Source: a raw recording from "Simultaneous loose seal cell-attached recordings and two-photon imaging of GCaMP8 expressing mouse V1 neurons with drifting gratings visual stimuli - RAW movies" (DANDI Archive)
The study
Neurons in layer 2/3 of mouse primary visual cortex were made to express jGCaMP8 or comparison calcium sensors by AAV injection. In lightly anaesthetized mice, cell bodies and neuropil were imaged while a loose-seal pipette recorded the action potentials of one neuron, to test how quickly and reliably fluorescence reports spikes.

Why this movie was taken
It is one recording of many, made to pair fluorescence with spikes across sensors and cells; it was not chosen for what it shows. Mouse 478342, jGCaMP8f (brighter when calcium rises), about 105 µm deep. Top panel: fluorescence. Bottom panel: dF/F against each pixel's 25th percentile in the clip, black -13.0% to white +70.5%. The pipette-recorded cell, a putative interneuron, is about 48% from the left and 59% from the top of each panel. Pixels 0.42 µm. Acquired at 122 Hz, 20 raw frames averaged per frame (about 0.16 s), so fast onsets are blurred; a 0-32.8 s excerpt, smoothed, with no motion or bleaching correction. Full-field gratings (1 Hz): 225° 1.8-3.8 s, 90° 5.8-7.8, 270° 9.8-11.8, 315° 13.8-15.8, 315° 17.8-19.8, 180° 21.8-23.8, 135° 25.8-27.8, 225° 29.8-31.8. Spikes were logged separately and are not drawn.

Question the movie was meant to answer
Does fluorescence in the recorded cell, other cells or neuropil change over the clip, when, and how does any change relate to the gratings and to the recorded cell's firing?

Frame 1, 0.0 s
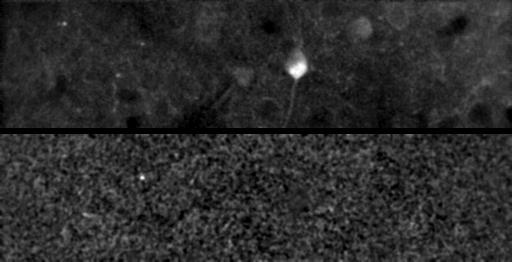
This is layer 2/3 of mouse visual cortex, where neuron cell bodies sit in neuropil, a felt of dendrites, axons and synapses. When a neuron spikes, voltage-gated channels admit calcium; jGCaMP8f binds it and brightens, then dims as calcium is buffered and pumped out. Synaptic input can also raise calcium locally in dendrites. Gratings drifting in different directions will test which elements are driven by vision, and the loose-seal pipette ties fluorescence to spikes in one putative interneuron. In other work, mouse V1 interneurons are often broadly tuned and pyramidal cells more selective.

The recorded cell is the dim soma beside a dark region and two faint oblique lines, probably the pipette, not the much brighter neighbour that sends out a long, thin process. That neighbour's brightness alone does not show activity: its dF/F is flat and near baseline, so high sensor expression or steadily raised calcium would fit better. Dark round gaps are probably unlabelled somata, nuclei or vessels.

Before any grating, the tissue looks quiet. The recorded soma does not stand out from the noise in dF/F, whereas one tiny punctum in the neuropil is clearly raised, possibly a spontaneously active bouton or spine. Silence in the soma cannot exclude isolated spikes.

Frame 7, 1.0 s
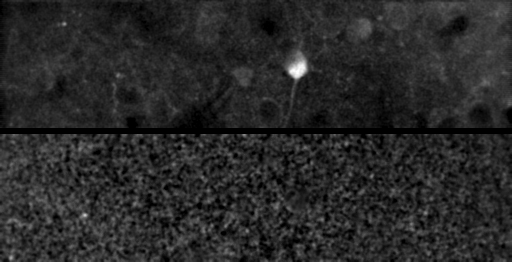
Without a grating on screen, the only activity that stands out is local and spontaneous, in single points of neuropil rather than whole cells. The punctum raised at the start fades to the noise within about 0.3 s. That speed fits a brief calcium transient in a bouton or spine, since jGCaMP8f releases calcium quickly, though a small shift in focus could also remove so small an object.

A second punctum, farther from the recorded cell, behaves differently: it is already faintly raised at the start and holds at about 30-45% dF/F to 1.0 s, with no clear decay. jGCaMP8f signals from single spikes in boutons halve in about 40 ms in brain slices (PMC12045362), so one spike cannot explain this. Repeated input or firing, or slow calcium clearance, could; so could a stably bright structure that happens to lie in the focal plane for now.

The recorded soma, its bright neighbour and the broad neuropil show no sustained change, giving a quiet baseline for the first grating at 1.8 s.

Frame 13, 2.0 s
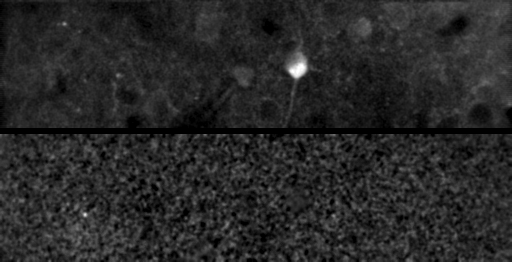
Before the grating starts, the neuropil has a brief spontaneous rise. At 1.1-1.3 s, dF/F lifts weakly across much of the field, most clearly on the side where the persistent punctum lies, and it is back near baseline by 1.5 s. Many axons and dendrites active together could produce this; in other work, V1 neuropil fluctuates coherently over at least 200 µm, more so under light anaesthesia (PMC5519560). A small focus shift could contribute. The bright neighbour stays flat and so looks dark against the raised surroundings, which argues against a uniform brightness change. The recorded soma does not separate from the noise.

The persistent punctum stays raised at about 40-45% dF/F to 2.0 s, varying no more than the noise. It shows no separate transients, so sustained calcium in a bouton or spine, or a bright structure sitting in the focal plane, fits better than repeated bursts. It precedes the 225° grating, so vision did not start it. In the first 0.2 s of that grating, no soma or broad neuropil response is clear yet.

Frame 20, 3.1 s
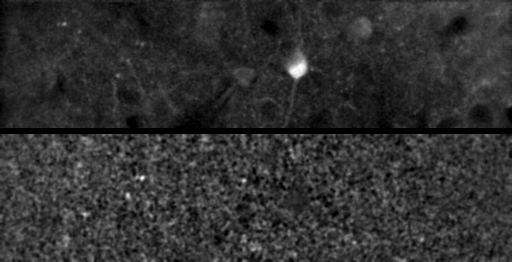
During the 225° grating, activity spreads to more elements of the neuropil while the somata stay quiet. dF/F lifts weakly across much of the field from about 2.1-2.3 s, reaches about 7% by 2.6-2.8 s and stays near that level to 3.1 s. The punctum that was briefly active at the very start becomes active again from about 2.3 s, peaks at 2.8-3.0 s and is still raised. Another, close to the recorded soma, peaks at 2.8 s, dips and partly recovers. A fainter third joins by 3.0 s. These are probably boutons or spines taking in calcium, and the dip and recovery suggest repeated entry. Spontaneous activity in one of them shows that it is not driven by vision alone.

The rise starts 0.3-0.5 s into the grating. That is later than the usual V1 latency, but a 1 Hz grating can delay responses until a preferred phase arrives. One trial cannot separate this from another spontaneous burst.

The persistent punctum keeps its level, so it does not track the stimulus. The recorded soma shows no resolvable rise despite the active punctum nearby, and the pipette logged no spikes from it. The bright neighbour stays flat.

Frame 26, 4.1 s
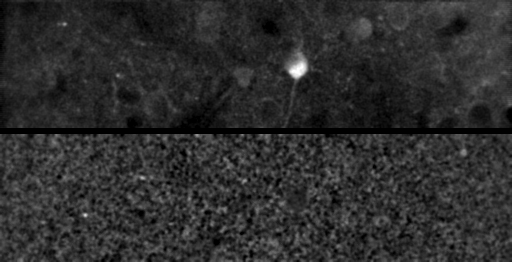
The neuropil goes on taking in calcium until the grating ends. dF/F holds at about 7-8% from 3.3 to 3.8 s, close to its level half a second earlier, then falls to about 4% by 4.1 s. The dip between the grating's two cycles is too shallow to show that these inputs follow the 1 Hz drift, so the evidence for visual drive is the timing, starting after onset and falling at offset. On one trial, a slow cortical rhythm remains possible.

The punctum near the recorded soma brightens sharply at 3.3 s, holds until 3.8 s and has lost more than half its signal by 4.1 s. Weaker puncta flank it in an oblique row, probably boutons on one axon or sites along one dendrite sharing the same activity.

A ring-shaped soma beside the bright neighbour's process rises briefly to about 25% at 3.4 s, the first whole-cell rise, probably a few spikes. The recorded soma and bright neighbour show no clear rise, and the pipette logged no spikes. The distant punctum still bright at 4.1 s is the persistent one, which was active before the grating and has ignored both its onset and its end.

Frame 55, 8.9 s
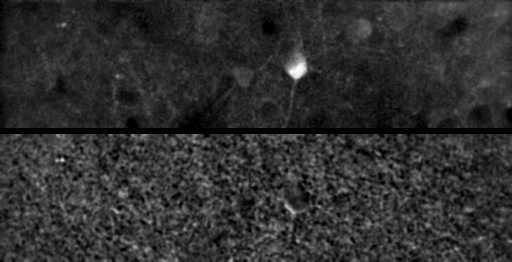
The 90° grating recruits neuropil inputs about twice as strongly as the 225° grating did, and the activity does not spread visibly to the recorded soma. After a small further lift at 4.3-4.6 s the neuropil quietens. It then rises within 0.3 s of the 90° onset, to about 12% dF/F at 6.2 s and 15% at 7.0 s, and collapses to about 3% at 8.0 s as the grating ends. A second rise tied to a grating favours visual drive over a free-running rhythm. The signal waxes and wanes during the grating, but two cycles are too few to prove locking to the drift. A weaker lift at 8.2-8.4 s, with no grating on screen, shows that bursts also occur without one.

Around 7.2 s scattered puncta and short stretches of process stand out, probably boutons, spines and dendrites taking in calcium together. The persistent punctum fades between 4.6 and 5.1 s and does not return with this grating, so it either stopped or left the focal plane.

The recorded soma stays dark against this rise, and the pipette logged no spikes: active surroundings alone do not make it look active. The bright neighbour rises only slightly, less than the neuropil. Its bright rim at 8.9 s, with doubled puncta elsewhere, reflects tissue displacement rather than calcium entry.

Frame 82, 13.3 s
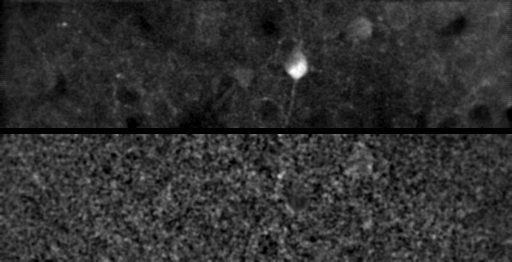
The 270° grating drives a strong burst of calcium entry into the neuropil, about as large as the 90° burst but with more bright puncta. By 10.2 s, 0.4 s after onset, dF/F reaches about 15% across the field and many boutons, spines or short dendritic stretches stand out. Unlike the 90° response it decays while the grating continues, to 8% at 11.2 s and baseline by 12.1 s. One punctum, the site active at the start of the clip and during 225°, stays bright until 11.8 s; it did not respond to 90°, so its input may be direction-tuned.

Cell bodies are now active both in and out of gratings. The ring-shaped soma beside the bright neighbour's process rises to about 35% at 9.0-9.3 s, with no grating on screen, and fades by 9.7 s. Another soma rises during the 270° grating, peaking at 10.7 s. A rounder, well-labelled soma is slightly raised at 13.3 s along with a weak spontaneous neuropil rise.

The pipette logs the recorded cell's first spikes, pairs at 9.0-9.1 and 10.8 s. Its soma lifts by only about 10% around each, hardly visible within the active neuropil, so an almost dark soma does not mean a silent cell. The first pair coincides with the ring-shaped soma's burst, which suggests shared spontaneous input.

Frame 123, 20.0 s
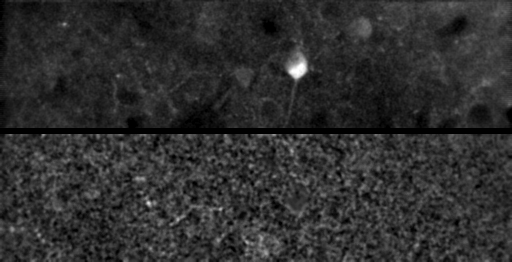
The 315° grating drives the neuropil on both presentations, and the recorded cell fires its first clear burst during the first one. Its triangular soma brightens from 14.8 s, one second after onset, and peaks near 40% dF/F at 15.1 s, about three times the surrounding neuropil. The pipette logged ten spikes at 14.6-15.0 s. The signal dips to about 20% by 15.4 s, rises a little after two more spikes at 15.7-15.8 s, and is lost by 16.7 s. Spikes therefore explain the rise better than out-of-focus neuropil does. During the second presentation the neuropil responds again, but the soma stays dark and no spikes were logged, so the response is not reliable.

The ring-shaped soma, active earlier without a grating, is raised at about 30% from 15.4 to 16.1 s and again, more weakly, from 18.9 to 20.0 s. Both rises grow late in the grating and run past its end, so visual drive is likely but spontaneous firing could add to it.

The neuropil is lowest at 17.2-17.4 s, climbs by 18.5 s and falls by 20.0 s. A kinked thin process running toward the recorded soma lights up on both presentations. The cell logged no spikes during the second, so the process is not simply carrying the cell's spikes; it may be a dendrite of it receiving input, or belong to another neuron.

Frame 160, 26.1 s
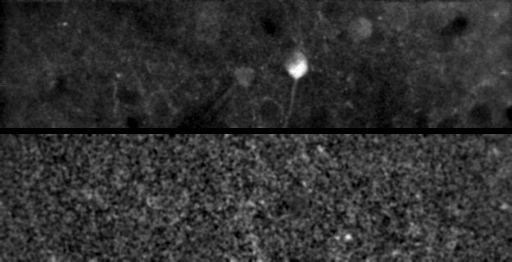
The 180° grating makes the recorded cell fire through most of its second half, and calcium rises in its soma with the spikes. The soma lifts from 22.6 s, reaches about 30% dF/F at 23.1 s and again at 23.6-23.8 s, and outlasts the neuropil, still at 26% when its surroundings have fallen to 5% at 23.9 s. The pipette logged 14 spikes at 22.5-23.9 s. This rise lasts longer than the one with 315° but peaks lower. The soma fades by 24.6 s and rises again to 20% at 25.1 s, with no grating on screen, after two logged spikes at 25.0 s: spontaneous firing.

The neuropil responds more modestly than to 90°, 270° or the first 315° grating. It rises within 0.3 s, holds near 10% with many bright puncta, probably boutons and spines, and is at baseline by 24.1-24.6 s. The punctum near the recorded soma, active with 225°, is bright again from 22.1 to 23.9 s.

The ring-shaped soma brightens to about 35% around its rim at 23.0 s and stays raised past the grating, so it responds to 180° as well as 315°. The kinked process is active again. The crescent on the bright neighbour at 20.5-21.6 s is tissue displacement. At 26.1 s, early in the 135° grating, the neuropil is only slightly raised, though the pipette already logs spikes from 25.9 s.

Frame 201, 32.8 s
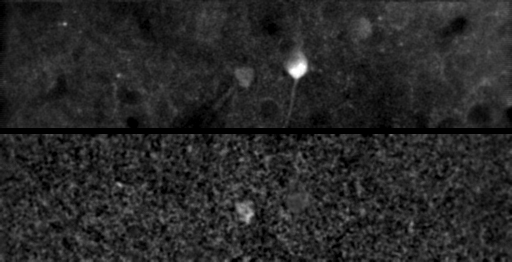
The 135° grating makes the recorded cell fire far more than any other, and its soma gives its strongest calcium signal. dF/F climbs from 20% at 26.2 s to about 100% at 27.9 s as the pipette logs 39 spikes at 25.9-27.9 s. Firing then stops, and the soma dims to about half by 28.4 s and to 10% by 29.7 s. No spikes were logged in that gap, so the glow at 28.7 s is calcium still being cleared and sensor still letting go of it. jGCaMP8f decay slows after trains in other work (PMC12045362).

During the second 225° grating the cell fires 18 spikes at 30.2-31.9 s. Its soma brightens from 30.3 s to 39% at 30.8 s, sags, and reaches 46% at 31.6 s. It decays until 32.6 s and rises again after two late spikes at 32.5-32.7 s. The first 225° presentation evoked no spikes, so cortical state may shape the response.

The neuropil response is large with 135° and small with 225°. A soma far beyond the bright neighbour and another on the opposite side of the field also respond to 135°. The bright neighbour itself rises by about 9%, more in absolute light than the neuropil around it, so it is not wholly inactive. The kinked process lights up with both gratings, as it did when the cell was silent. A spot within the pipette stays raised whatever the cell does, so it is probably pipette movement.

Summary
Layer 2/3 neurons and their surrounding axons and dendrites admit calcium when active, and jGCaMP8f reports this as brightening. The neuropil rises with all eight gratings, within about 0.3-0.5 s of onset, and falls near offset. Its mean rise is largest with 135° (about 14% dF/F) and smallest with 225° (about 6% both times). Weaker rises at 1.1-1.3, 8.2-9.2 and 13.1-13.4 s came without a grating.

The recorded soma showed no clear rise during the first three gratings. It rose with the first 315° grating (14.8-16.4 s, peak about 40%), not with its repeat, then with 180° (22.6-24.3 s, about 30%). Its largest signal came with 135°, climbing from 26.2 s to about 100% at 27.9 s and decaying until about 29.7 s. It rose again with the second 225° grating (peak 46% at 31.6 s). The brightest neighbour changed little, by about 9% at most, during 135°.

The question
Yes: fluorescence changes in the recorded soma, other somata and neuropil, mostly during gratings. The recorded cell's rises follow its logged spikes. Bursts of 10, 14, 18 and 39 spikes went with peaks of about 40, 30, 46 and 100%; the two gratings with no spikes in the middle of comparable neuropil activity, 90° and the second 315°, left the soma dark. Contamination by neuropil therefore cannot explain its signal. Isolated pairs of spikes gave at most about 10% and were easily missed. Spikes began within gratings but not reliably: 225° evoked none and then 18, 315° evoked 12 and then none. The ring-shaped soma was active with 315° and 180°, but also at 9.0-9.3 s with no grating, so it is not purely visually driven.

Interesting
1. Single puncta differ in the directions they follow. One about 13 µm from the recorded soma was strongly active with both 225° presentations and 180°, and little with the rest. Another was active with 225°, 270°, 315° and 180° on every presentation, but not with 90° or 135°. They are probably direction-tuned boutons or spines. I am confident of the pattern and less of the tuning, since four directions were shown once. Randomized repeats with motion correction would test it.

2. The recorded cell fired 92 of its 94 logged spikes after 9.1 s and 90 after 14 s, and 225° drove it only on the second presentation while the neuropil response was the same size. Pipette and fluorescence agree, so firing changed rather than visibility. Brain state, or mechanical effects of the pipette, could be the cause, and the 135° peak could be preference or timing. Interleaved directions and a state measure such as EEG would separate these.

3. After the 135° train the soma's signal took about 0.5 s to halve, although no spikes were logged for over 2 s. In brain slices, jGCaMP8f in boutons halves in 41 ms after one spike and 123 ms after ten (PMC12045362), so the soma's tail is long even for a train. Slow clearance from a soma, calcium-binding proteins in an interneuron, or slowing of the sensor itself could each contribute. I am confident of the tail, not its cause. Comparing the unaveraged 122 Hz decay after single spikes and after trains, in interneurons and pyramidal cells, would help.

